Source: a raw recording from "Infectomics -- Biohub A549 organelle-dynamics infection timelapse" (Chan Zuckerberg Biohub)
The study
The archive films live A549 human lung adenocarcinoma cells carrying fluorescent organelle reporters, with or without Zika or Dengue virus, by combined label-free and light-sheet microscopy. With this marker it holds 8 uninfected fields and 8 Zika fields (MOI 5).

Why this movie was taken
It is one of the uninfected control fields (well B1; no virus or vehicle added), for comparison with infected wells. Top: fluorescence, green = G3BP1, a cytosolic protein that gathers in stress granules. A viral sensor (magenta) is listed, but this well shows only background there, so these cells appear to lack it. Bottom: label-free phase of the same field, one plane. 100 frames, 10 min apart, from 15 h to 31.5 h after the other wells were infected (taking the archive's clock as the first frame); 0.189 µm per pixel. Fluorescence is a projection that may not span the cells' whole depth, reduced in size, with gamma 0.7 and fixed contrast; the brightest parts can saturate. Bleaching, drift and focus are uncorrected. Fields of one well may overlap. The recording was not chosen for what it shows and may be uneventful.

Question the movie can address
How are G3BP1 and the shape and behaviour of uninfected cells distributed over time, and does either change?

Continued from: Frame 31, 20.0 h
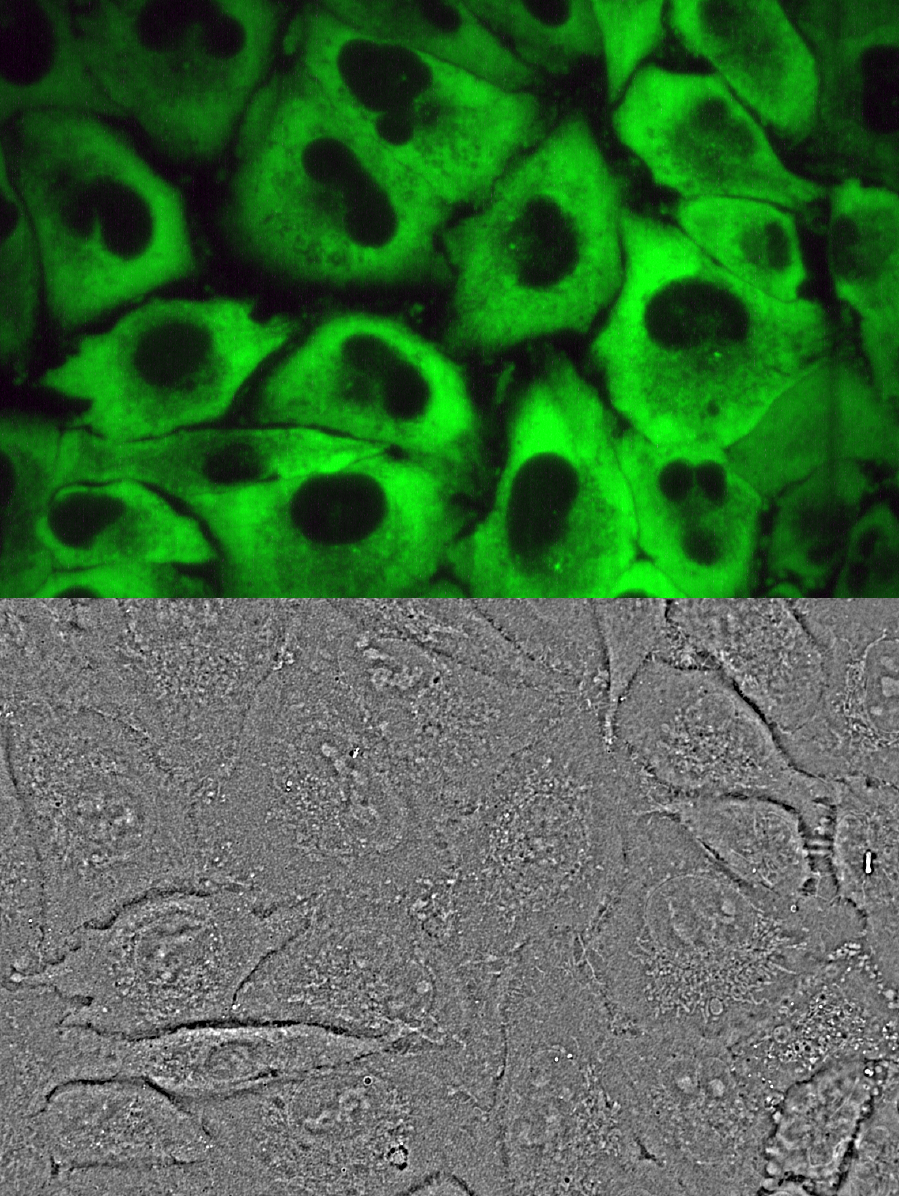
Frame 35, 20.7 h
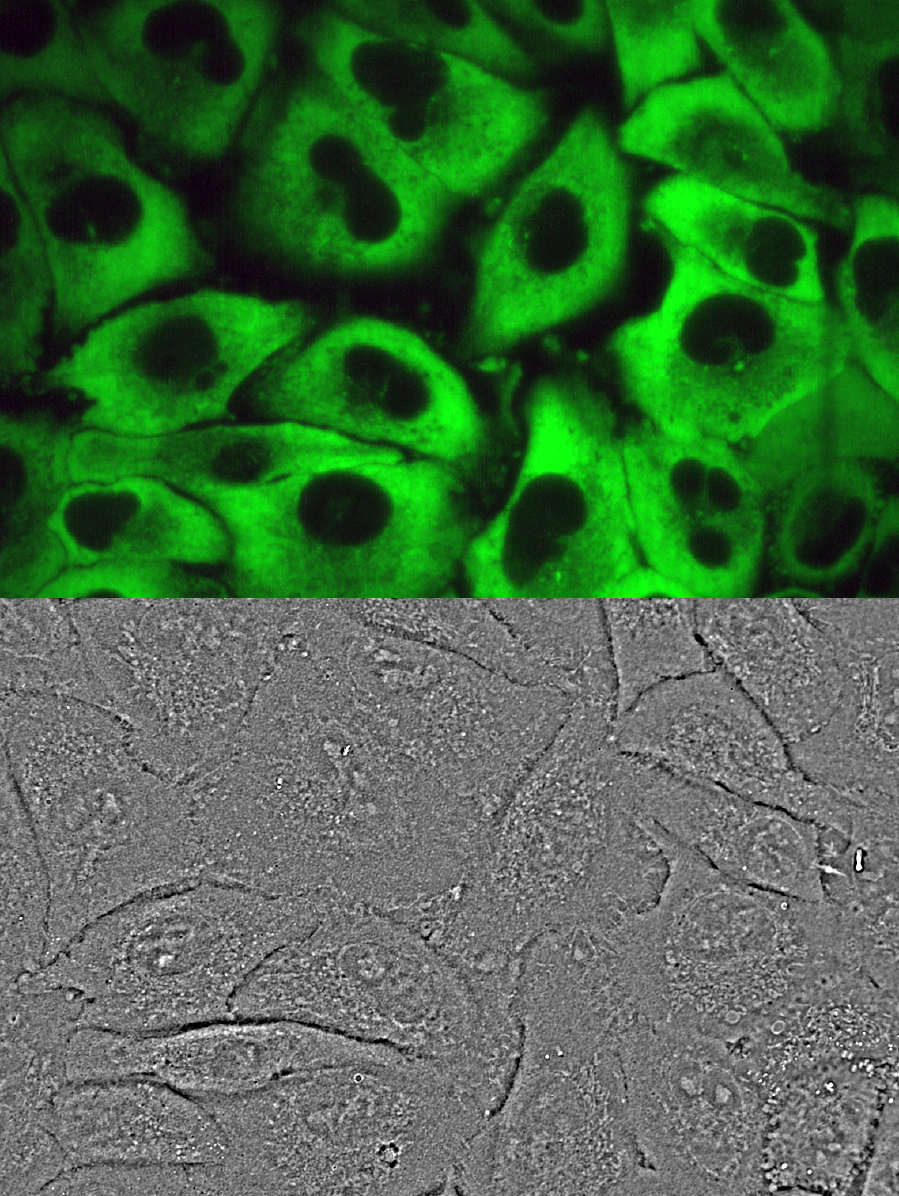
The two daughters of the 19.7–19.8 h division are rebuilding interphase nuclei. In the inner daughter, the small, hazy G3BP1-poor nucleus enlarges steadily and becomes a large, sharply dark one by 20.5 h, then indents on one side; its sister's does much the same. Chromatin decondensation and nuclear import probably drive this swelling behind a resealed envelope that keeps G3BP1 out. Meanwhile the inner daughter elongates, and the several strands between them dwindle to one short refractile line, perhaps a retraction fibre or midbody bridge.

The lower-right corner daughters recover in parallel: the inner one has a clear oval nucleus by 20.3 h, and its sister's G3BP1-poor nucleus lies at the field edge.

The central cell retracts its left side and becomes diamond-shaped, while the large right-hand cell's facing edge turns concave, opening a gap. Bright G3BP1-containing scraps between cells are probably left by retraction. Puncta stay few, and the one at the right-hand cell's nuclear notch persists. Thus neither division nor retraction triggers visible granule formation.

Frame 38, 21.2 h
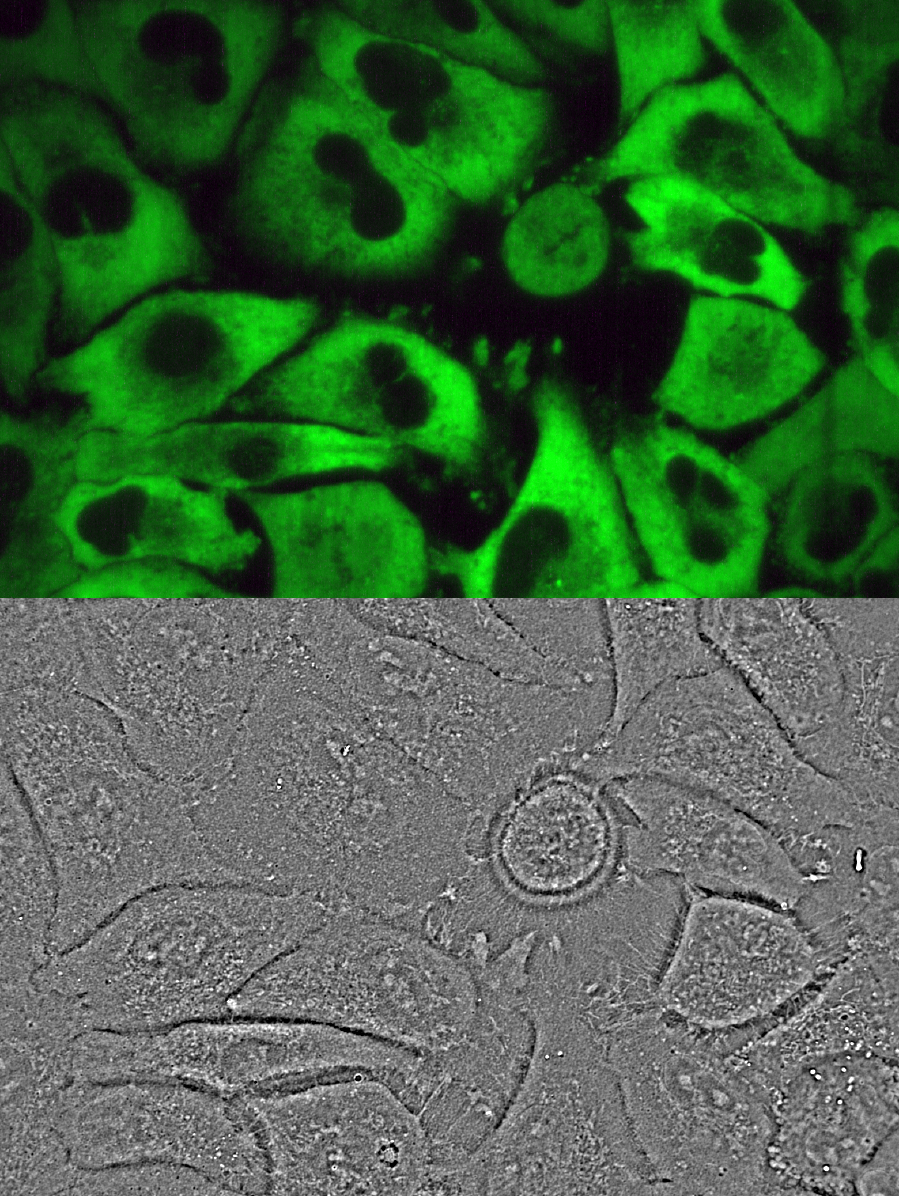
Three neighbouring cells enter mitosis within about 20 minutes, and none forms obvious stress granules. In the diamond-shaped central cell, the G3BP1-free nucleus is lost between 20.8 and 21.0 h as the edges pull in. By 21.2 h it is a smooth sphere crossed by a thin G3BP1-poor line, probably a metaphase plate seen edge-on. The large right-hand cell and the large lower cell follow between 21.0 and 21.2 h: G3BP1 floods their nuclear areas as both contract, fitting nuclear envelope breakdown.

The right-hand nucleus folds more deeply around its notch just beforehand; in other cells, dynein pulling near centrosomes indents the envelope before it breaks. Cortical actomyosin tension and adhesion release probably drive the rounding. Phase shows radial retraction fibres anchoring these cells, which may guide respreading. The widened gaps and G3BP1-containing scraps therefore reflect mitotic retraction, not cell loss, and the central cell's earlier narrowing may have begun it.

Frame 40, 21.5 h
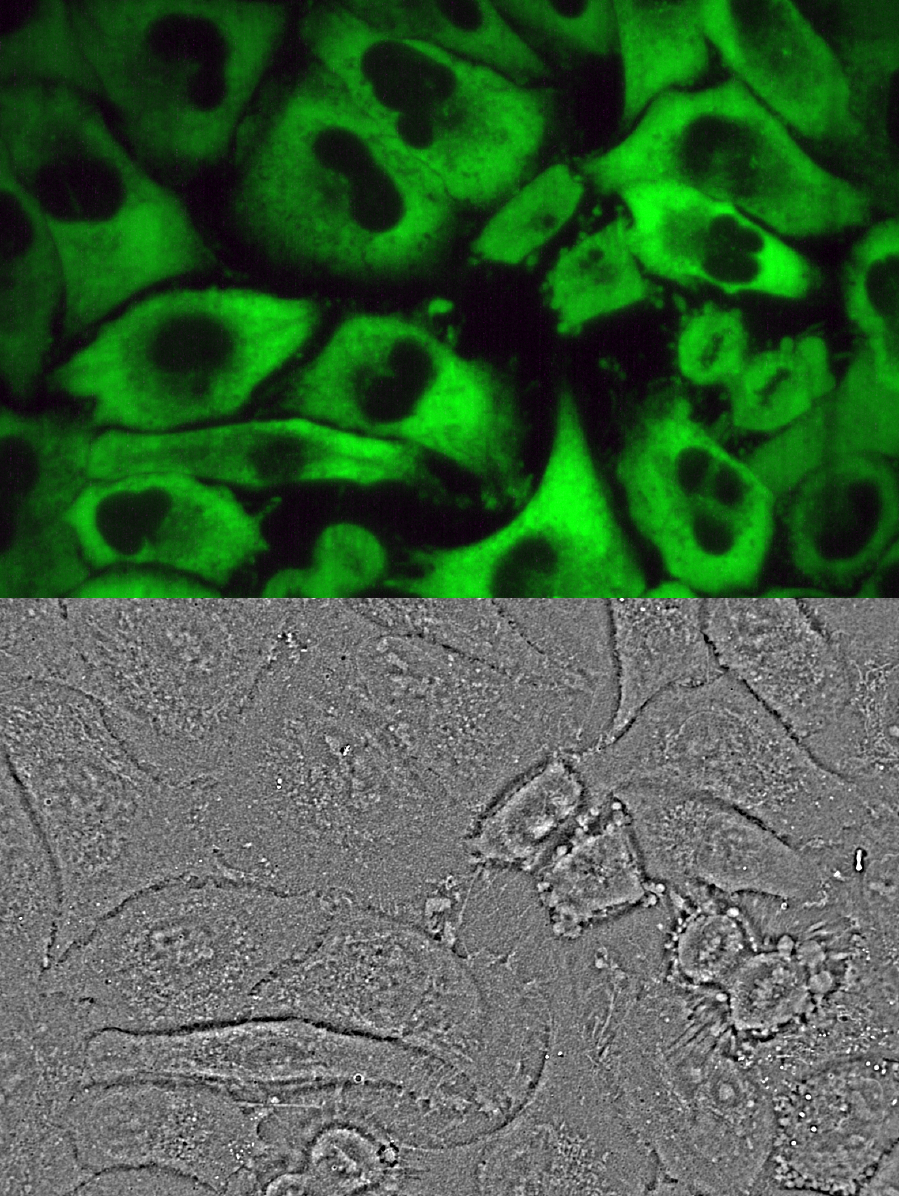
All three mitotic cells divide within the last ten minutes of this interval, confirming the mitotic reading, and G3BP1 stays free of obvious granules throughout. At 21.3 h the right-hand cell has rounded into a sphere, while the lower cell holds a G3BP1-poor ring around a brighter centre, probably chromosomes arranged around the spindle.

By 21.5 h the central cell has become two separate, angular daughters with only small G3BP1-poor spots, perhaps reforming nuclei. The right-hand daughters still touch, and each contains a slender G3BP1-poor bar that fits compact, segregated chromatin. The lower cell is constricted into two rounded parts at the field edge, suggesting a cleavage furrow. Phase shows blebs around the new daughters, which probably relieve cytoplasmic pressure as actomyosin contracts. Anaphase onset itself fell between frames.

The cell left of the gap spreads a ragged lamella into the vacated space. The clustered timing may reflect shared ancestry or chance.

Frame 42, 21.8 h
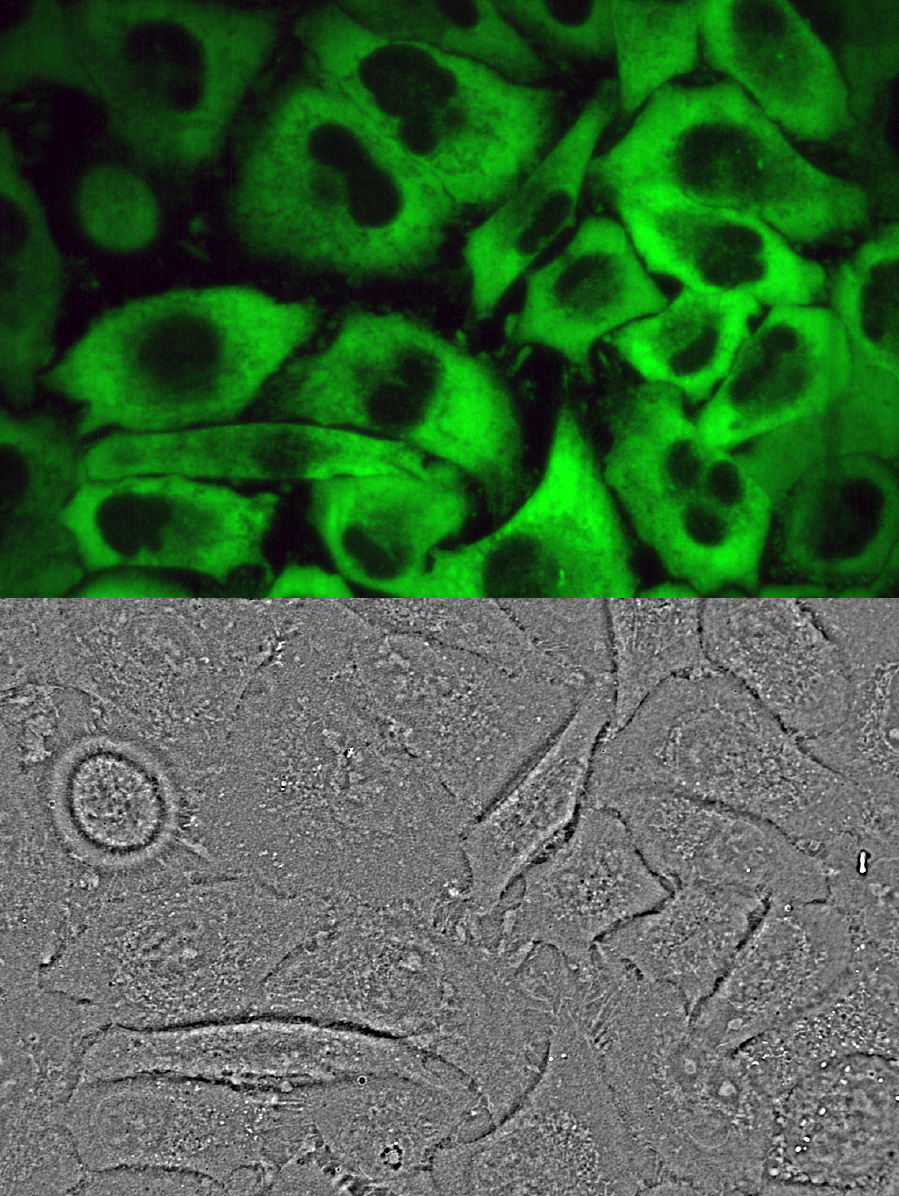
The new daughters return to interphase form within 20 minutes: they respread into the space their mothers vacated while rebuilding nuclei that exclude G3BP1. By 21.7 h most blebs are gone and edges have flattened, as cortical contraction probably eases and adhesions re-form, perhaps along retraction fibres. The central pair become one spindle-shaped and one polygonal cell. The right-hand pair's slender chromatin bars widen into curved G3BP1-poor nuclei, probably through decondensation and nuclear import. Some of these nuclei remain hazier than interphase ones, perhaps because cytoplasm lies above them. The visible daughter of the lower cell also spreads and regains a nucleus, supporting division there.

The large cell at the upper left now rounds up. Still spread with a notched nucleus at 21.7 h, it is a haloed sphere by 21.8 h, its G3BP1 filling the former nuclear area and fibres trailing from its edge. This is probably mitotic entry, though chromosomes are unseen. No granule response accompanies any of these transitions; the few puncta stay juxtanuclear.

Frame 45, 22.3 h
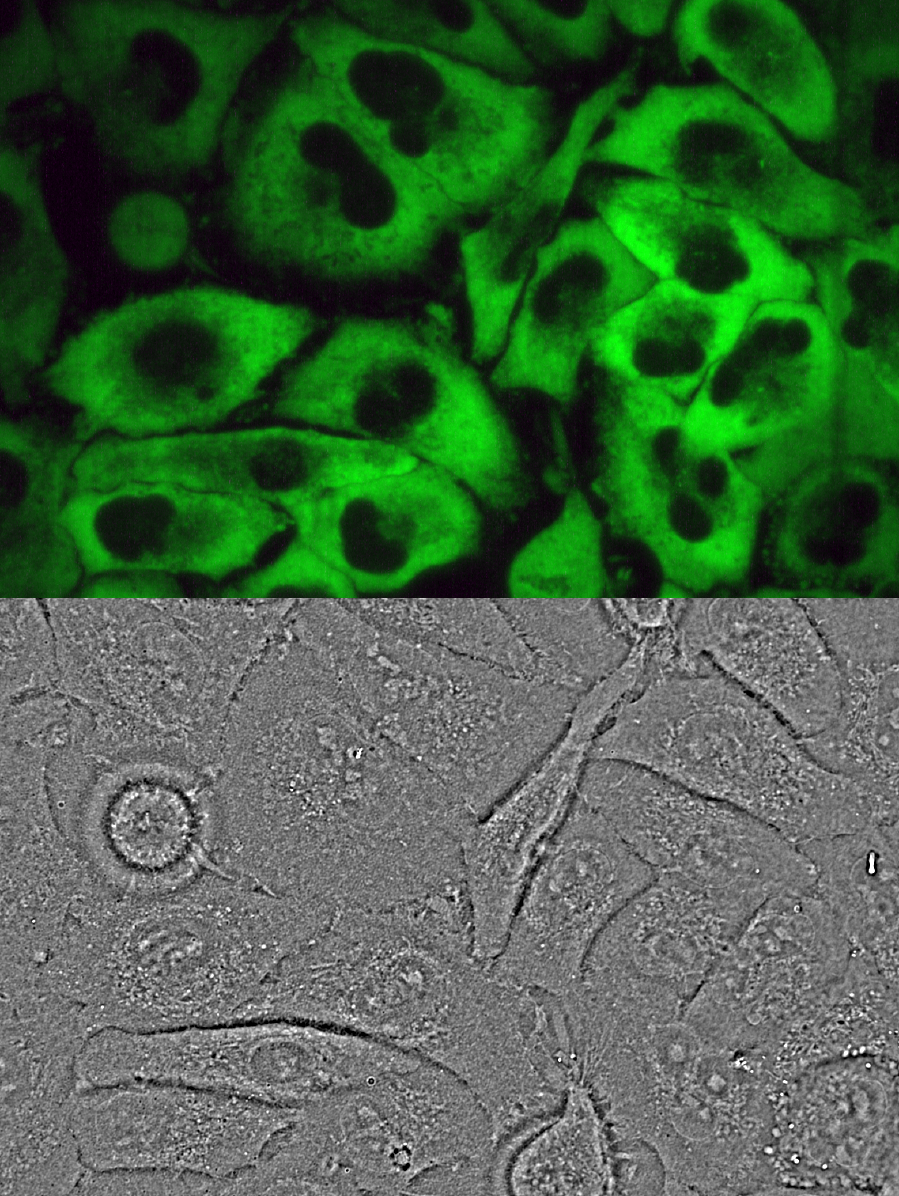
The lower-central cell now enters mitosis, probably the latest in this run of divisions. It first draws in the long point that reached up between its neighbours. Its nucleus is still distinct at 22.0 h but gone by 22.2 h, as G3BP1 fills the area, consistent with nuclear envelope breakdown. A G3BP1-poor band already crosses it at 22.2 h and persists at 22.3 h in the compact, thick-edged cell, and is probably its condensed chromosomes gathering at a metaphase plate. Fine strands left in the vacated gap are probably retraction fibres. A cell at the top edge also retracts and turns refractile, perhaps entering mitosis too.

The upper-left sphere stays round for 30 minutes and shifts inward, still tethered by fibres. That duration fits mitosis, but no plate or furrow confirms it.

The earlier daughters continue spreading: the right-hand pair's nuclei enlarge into dark, lobed shapes, while the central polygonal daughter extends toward the gap as its spindle-shaped sister lengthens. G3BP1 shows no granule response.

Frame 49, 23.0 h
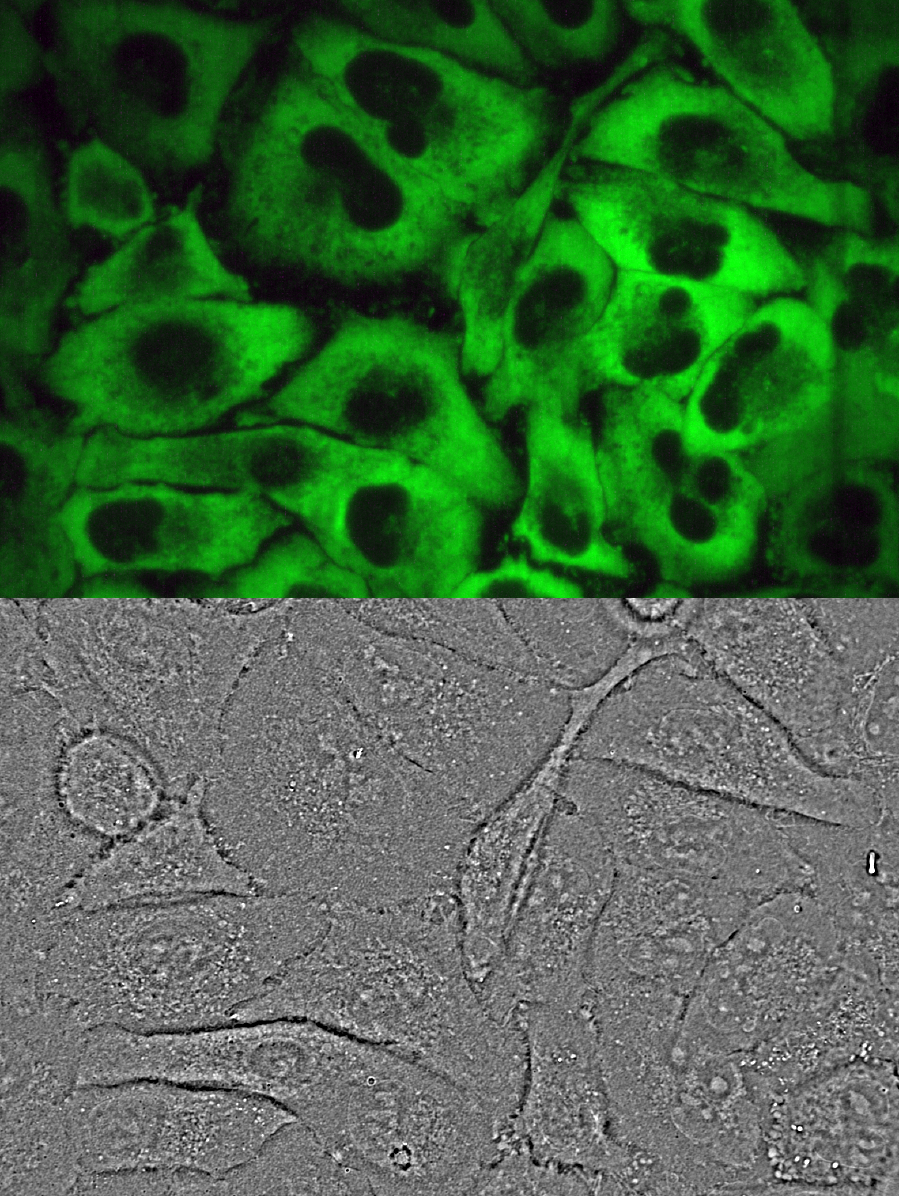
The two cells that had rounded up now divide, confirming mitosis in both. The upper-left sphere becomes two blebbing daughters by 22.5 h, 30–50 minutes after rounding. Its lower daughter spreads into a triangle with a hazy G3BP1-poor nucleus, while the upper one stays taller and haloed, so sisters re-adhere at different rates.

In the lower-central cell, a G3BP1-poor chromatin bar sits near the visible end at 22.5 h, and by 22.7 h a daughter has separated from its sister at the field edge, where the sister's own nucleus is visible by 22.8 h. The daughter in view re-extends a point up the gap its mother left, which supports respreading guided by retraction fibres. An oval nucleus clears by 23.0 h as the envelope probably reseals and imports protein. The bright fragments along its ragged lower margin are probably blebs or retraction remnants, not stress granules.

The cell at the top edge has a ragged, probably blebbing outline at 22.5–22.8 h, and a haloed round body sits there at 23.0 h, so it may have divided out of view. An earlier right-hand daughter resolves a second round nuclear lobe, while the three-compartment cell stays unchanged. Cytoplasmic G3BP1 remains dispersed.

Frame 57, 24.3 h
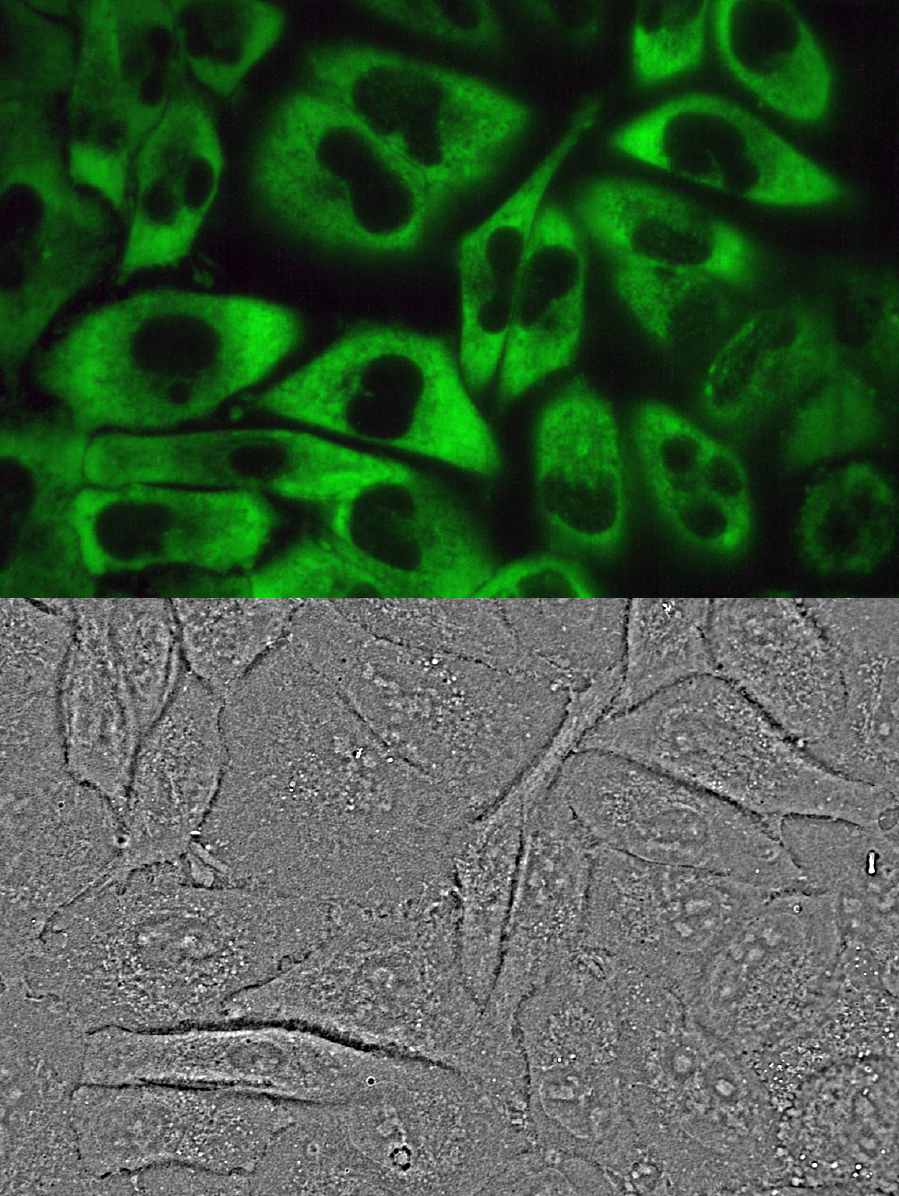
The sheet keeps proliferating without a granule response. The dim upper-left cell has lost its clear nucleus by 23.3 h and rounds by 23.5 h around a ragged G3BP1-poor mass, probably its chromosomes. It becomes two blebbing cells by 23.8 h, and by 24.3 h the daughters, a narrow wedge and a polygonal cell, have spread and regained nuclei. The taller daughter of the 22.5 h division flattens by 23.5 h, so its re-adhesion was delayed rather than failing; both sisters are elongated by 24.3 h. The round body at the top edge respreads from 23.5 h, as a late daughter would.

At 24.3 h phase shows the sheet still spread, so the abrupt G3BP1-poor gaps are a higher fluorescence plane, not retraction. This plane misses thin lamellae and grazes the tops of the flatter right-hand cells, where G3BP1 streaks probably mark cytoplasm in nuclear folds rather than granules. The central spindle-shaped daughter's hazy nucleus turns sharp, correcting my earlier suggestion: the haze probably came from cytoplasm below the nucleus. The three compartments persist and contain nucleolus-like bodies in phase, favouring nuclear lobes over vacuoles.

